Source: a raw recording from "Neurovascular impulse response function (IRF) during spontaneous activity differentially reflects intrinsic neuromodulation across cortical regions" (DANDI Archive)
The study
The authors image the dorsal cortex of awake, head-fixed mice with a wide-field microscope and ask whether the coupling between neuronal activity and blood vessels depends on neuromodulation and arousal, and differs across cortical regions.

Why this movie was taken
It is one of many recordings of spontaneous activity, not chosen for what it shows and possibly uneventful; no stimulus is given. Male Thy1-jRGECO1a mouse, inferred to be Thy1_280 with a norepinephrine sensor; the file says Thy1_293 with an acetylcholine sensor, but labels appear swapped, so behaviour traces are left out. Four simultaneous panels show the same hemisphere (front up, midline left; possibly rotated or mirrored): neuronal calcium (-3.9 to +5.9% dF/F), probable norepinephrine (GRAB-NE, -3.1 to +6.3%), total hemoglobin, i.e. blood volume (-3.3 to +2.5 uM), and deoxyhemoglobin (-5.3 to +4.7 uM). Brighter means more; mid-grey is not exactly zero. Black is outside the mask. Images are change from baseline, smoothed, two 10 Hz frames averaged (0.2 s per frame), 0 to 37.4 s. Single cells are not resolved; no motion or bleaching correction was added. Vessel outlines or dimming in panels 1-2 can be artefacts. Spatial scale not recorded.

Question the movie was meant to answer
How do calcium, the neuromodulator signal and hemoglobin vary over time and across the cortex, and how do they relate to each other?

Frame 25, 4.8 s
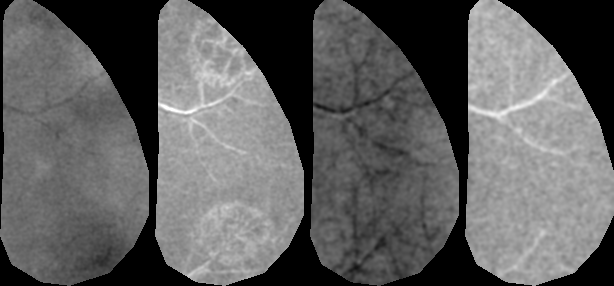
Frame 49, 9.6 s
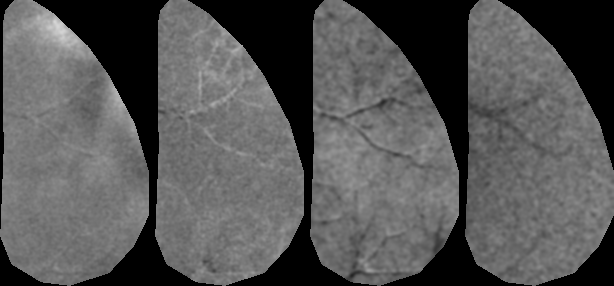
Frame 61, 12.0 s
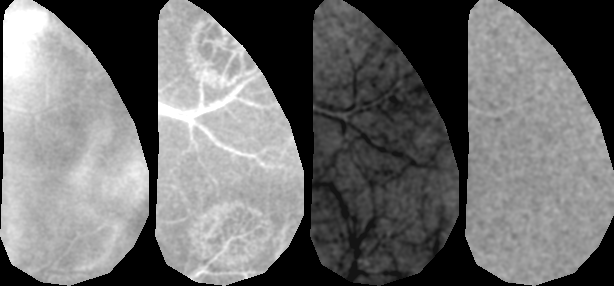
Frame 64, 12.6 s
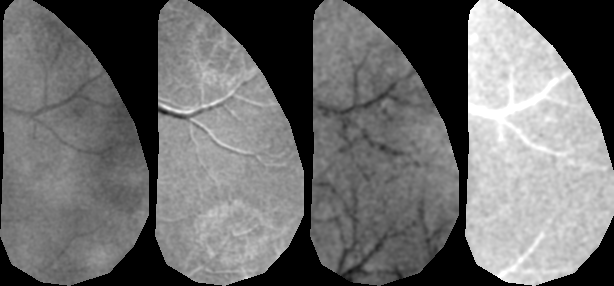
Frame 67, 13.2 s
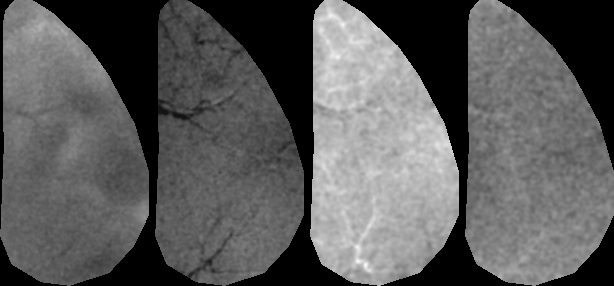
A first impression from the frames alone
Two sensor patches may separate real transmitter change from hemoglobin absorption. Two rounded patches rise above their surroundings in many episodes (4.2 to 6.4, 11.6 to 12.0, 15.2 to 16.0, 23.2 to 24.4 s). Their excess fades at 13.2 s, and the frontal patch reverses at 32.0 to 32.2 s. The posterior patch stays bright at 6.4 s after the vein in the same panel has turned dark. Absorption scales all emitted light by about the same fraction, so uneven expression alone should not create extra dF/F; a ligand response diluted by background fluorescence outside the patch would. The patch-minus-surround signal may therefore be more resistant to absorption than the tissue mean, whose relation to blood the notes leave unresolved. Vessel meshes inside the patches, and local frontal filling at 32 s, show that residual absorption still matters.

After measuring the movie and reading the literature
Sensor patches track blood volume, not norepinephrine alone
Two round patches in a mouse-brain norepinephrine movie brighten more than their surroundings, but in every patch measured (7 recordings of patches, 3 mice) this extra signal follows blood volume at least as closely as the surrounding signal does, so it is not shown to be a cleaner norepinephrine readout.

The decisive tests, an inert or mutant sensor and a baseline-fluorescence map, could not be run. What is seen is a spatial pattern locked to blood volume; its cause is untested.

A GRAB sensor brightens when norepinephrine rises, but blood also dims green fluorescence. The first reader saw two rounded patches brighten beyond their surroundings and reasoned that, because absorption dims everything equally, the excess should be mainly transmitter and more resistant to blood.

The patches are there. The frontal excess swings from -0.96 to +0.88% and the posterior from -0.44 to +0.76%; they fade at 13.2 s, and the frontal one reverses at 32 s. The excess lies in a rim and mesh, confirmed on held-out halves in 7 of 7 patch traces. Patches recur in 4 of 5 other movies, over three mice in all; five of the seven traces come from one mouse.

The claim of resistance fails. Excess follows patch blood volume beyond time-shift nulls in 7 of 7 traces, blood leading slightly in 6. Local hemoglobin explains more of the excess than of the ring signal in 7 of 7, and in 6 of 7 after smoothing. At 6.4 s, offered as independence from blood, patch blood volume was still 1.5 uM low.

The premise also looks incomplete. Frame-to-frame changes, presumably too fast for the sensor, are also larger in the patch in 7 of 7 traces (1.06-1.13), and in Thy1_301 they are locked to blood (r -0.76). The patches thus seem to amplify the whole channel rather than ligand alone; individual values are close to the range of ordinary discs.

Several measurements go the other way. After lagged hemoglobin regression, the excess still follows the ring sensor signal in 7 of 7 traces (0.37-0.76, nulls 0.16-0.25), and this gain is larger at the patches than at most other places. Ring signal alone predicts the excess as well as blood does for the main posterior patch, and better in the contiguous movie. Whole-patch sensitivity to blood exceeds the ring's in only 5 of 7. The pupil comparison is mixed: in Thy1_301 the relation vanishes after hemoglobin is removed, in Thy1_288 one remains (0.51). And norepinephrine constricts vessels, so predictability from blood cannot prove artefact.

Residual uneven absorption in regions of higher optical gain is therefore the best reading, about 65%; real ligand gain as the main cause about 25%. Fixed-pathlength correction in a related system is a plausible, inferred mechanism. Linear averaging and smoothing cannot make such patches; the authors' earlier correction could. The nearest opened paper, PMC12119086, found widefield GRAB-NE responses similar to inert GFP. The source paper was not found.

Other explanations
1) Uneven expression with background dilution, real ligand dF/F larger in the patch: about 25% as the main cause. For: 7/7 partial correlation beyond Hb, patch-specific gain. Against: islands near ring gain; fast non-ligand-like changes share the gain (7/7, though single values lie near the edge of the away-disc range 0.95-1.12); zero lag with HbT. The same dilution would also enlarge an absorption artefact.
2) Focus, window contact or curved-glass optics making the patch: may underlie either cause, untested. For: posterior patch missing in another recording of the same mouse; methods paper says curved glass samples different depths. Against: recurring frontal patches also suit injection or expression sites.
3) Real norepinephrine hot spots with local constriction: about 5%. Against: no NE lead in 6/7 traces.
4) Noise, clipping, splicing: below 1%.

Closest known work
PMC12119086 (opened in part), nearest: widefield GRAB-NE1m responses resemble inert GFP responses, and hemodynamic occlusion is heterogeneous over cortex and depth. Same: hemoglobin strongly affects a GRAB-NE widefield signal and varies in space. Differs: locomotion and visual events, no patch-minus-ring comparison, no simultaneous HbT. Left as new: only the descriptive rim-and-mesh patches and that subtraction of a ring does not remove blood.
PMC11177117 (opened in part): GRAB-ACh with 525/625 nm hemoglobin and model-based correction; says brightness variation should not affect relative changes. Differs: ACh sensor, neonatal sinus AAV, no patch analysis in passages read.

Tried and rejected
Excess as absorption-resistant: against in 7/7 unsmoothed and 6/7 low-passed comparisons with ring NE.
First mesh analysis chose mesh by gain on the same data, circular; replaced by held-out halves.
Away-disc control: HbT-difference coefficient not patch-specific; gain is.
Pupil, 25 bins each, 3 movies, mixed: Thy1_301 excess r -0.90, partial after Hb 0.02; other2 -0.09, partial 0.02; Thy1_288 0.03, partial 0.51 (ring partial 0.85, 0.22 in other2, 0.43 in Thy1_301). Not available for the main session. Hb and pupil are collinear in Thy1_301, so this is weak.
Global NE-HbT minimum: within 0.2 s of zero in 6/6 movies; NE leads by 0.2 s in 2, blood by 0.2 s in 3, zero in 1.

